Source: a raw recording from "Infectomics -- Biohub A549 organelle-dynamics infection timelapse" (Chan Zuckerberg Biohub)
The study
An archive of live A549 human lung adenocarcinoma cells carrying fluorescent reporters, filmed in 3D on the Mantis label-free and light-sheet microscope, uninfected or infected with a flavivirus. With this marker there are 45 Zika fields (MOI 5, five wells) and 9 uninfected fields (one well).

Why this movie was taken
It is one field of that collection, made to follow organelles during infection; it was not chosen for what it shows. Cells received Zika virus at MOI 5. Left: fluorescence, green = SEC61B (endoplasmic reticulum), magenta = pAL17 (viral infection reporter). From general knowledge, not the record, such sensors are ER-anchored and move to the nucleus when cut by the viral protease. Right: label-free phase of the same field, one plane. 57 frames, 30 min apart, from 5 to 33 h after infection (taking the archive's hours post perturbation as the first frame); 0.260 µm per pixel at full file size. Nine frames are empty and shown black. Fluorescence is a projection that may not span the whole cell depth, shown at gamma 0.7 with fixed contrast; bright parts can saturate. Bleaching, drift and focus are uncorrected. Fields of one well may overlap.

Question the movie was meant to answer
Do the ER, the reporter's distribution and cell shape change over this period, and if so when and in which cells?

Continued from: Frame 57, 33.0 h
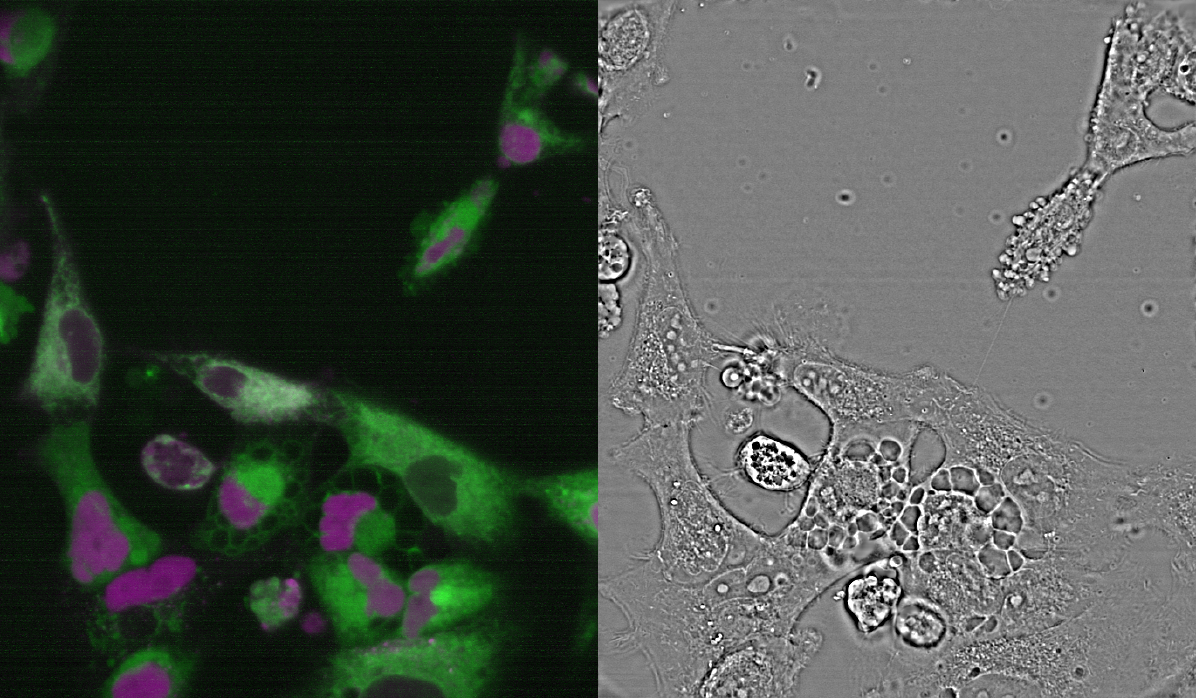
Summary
Zika builds its proteins and replication sites on the ER. The viral protease is expected to cut pAL17, letting it enter nuclei, while SEC61B shows the ER itself. At 5 h the cells were spread, with reticular ER and dim nuclear pAL17. The reporter-only cell loaded its nucleus from about 7 h, several neighbours followed by 9.5–12.5 h, two sister cells born at 14.5 h did so from 19.5–21 h, and the lower right-hand cell from about 21.5 h. This staggering suggests that cells reach detectable protease activity at different times.

Many releasing cells held a compact ER mass in a bent or lobed nucleus while still migrating. Some bent nuclei and dense ER preceded clear release. From 27 h, large vacuoles formed in two releasing cells, which stayed attached to 33 h, and pale pockets opened in a third, which died at 32 h. Releasing cells fragmented, probably by apoptosis, at 24, 30.5 and 32 h, the last two being the sisters; one cell had died by 11.5 h without visible release. Four divisions were seen, at about 10, 14, 26 and 32 h. The upper left-hand cell never showed release before the last of these.

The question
Yes, with limits on cause. The reporter redistributes most clearly, from 7–8 h in the reporter-only cell and by 12.5 h in several SEC61B-positive cells, while the upper left-hand and upper right-hand nuclei remain dark. Across the field, the correlation between pAL17 and SEC61B falls from about 0.5 at 5 h to about −0.1 at 22.5 h. It falls likewise in an infected field from another well (0.6 to 0.2), but stays near 0.5–0.6 in two overlapping uninfected fields. ER compaction beside deformed nuclei is evident at 12.5–20 h, and the SEC61B honeycomb appears at 27–33 h; the uninfected frames inspected showed no comparable honeycomb or widespread nuclear loading.

Shape changes include migration, repeated blebbing, division and fragmentation. These are not specific signs of infection: uninfected cells also moved, divided, blebbed, lost pAL17 puncta and occasionally died, and one had a lobed or multiple nucleus around dense ER. No independent viral marker is shown, so neither viral cause nor uninfected status can be assigned to individual cells. Projection depth, crowding and focus limit weak nuclear gains, and some cells leave or enter the field.

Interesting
1. The compact ER mass stays intact while vacuoles fill the periphery, and SEC61B globules move independently of it. Zika gathers ER into a ring around the centrosome and Golgi in astrocytoma cells (PMC8699624), replication sites cluster beside the microtubule-organising centre in A549 cells (PMC13288479), and small ER clusters elsewhere merge into perinuclear ones (PMC10754076). The mass may therefore be a replication region and a centrosome-Golgi area at once, and some globules could be its precursors. I am confident that they are separate structures here, but not of their identities. Staining for NS3, double-stranded RNA, GM130 and pericentrin, with correlative electron microscopy, would test this, and endosomal markers would identify the vacuoles.

2. The isolated cell's lower daughter blebs and recovers several times from 17.5 h, so blebbing does not commit it to death; its fate after 28.5 h is less certain. Cycling actomyosin contraction with weak adhesion is likely, and since uninfected cells also bleb, a link to infection is unproven. Myosin and caspase reporters, ROCK inhibition and counts of bouts in control fields would test it.

3. The lower right-hand cell loads its nucleus from about 21.5 h, divides at 26 h, and its daughters regain that level within about half an hour of re-forming nuclei; the isolated cell's daughters also refill quickly. Cells that divide with dark nuclei leave dark daughters: one such pair stayed dark for about five hours, the other to the end at 33 h. Re-import of reporter cut before division is therefore likely. A protease inhibitor added at mitosis and an uncleavable pAL17 would test this, and viral RNA staining would show whether dark lineages are infected.

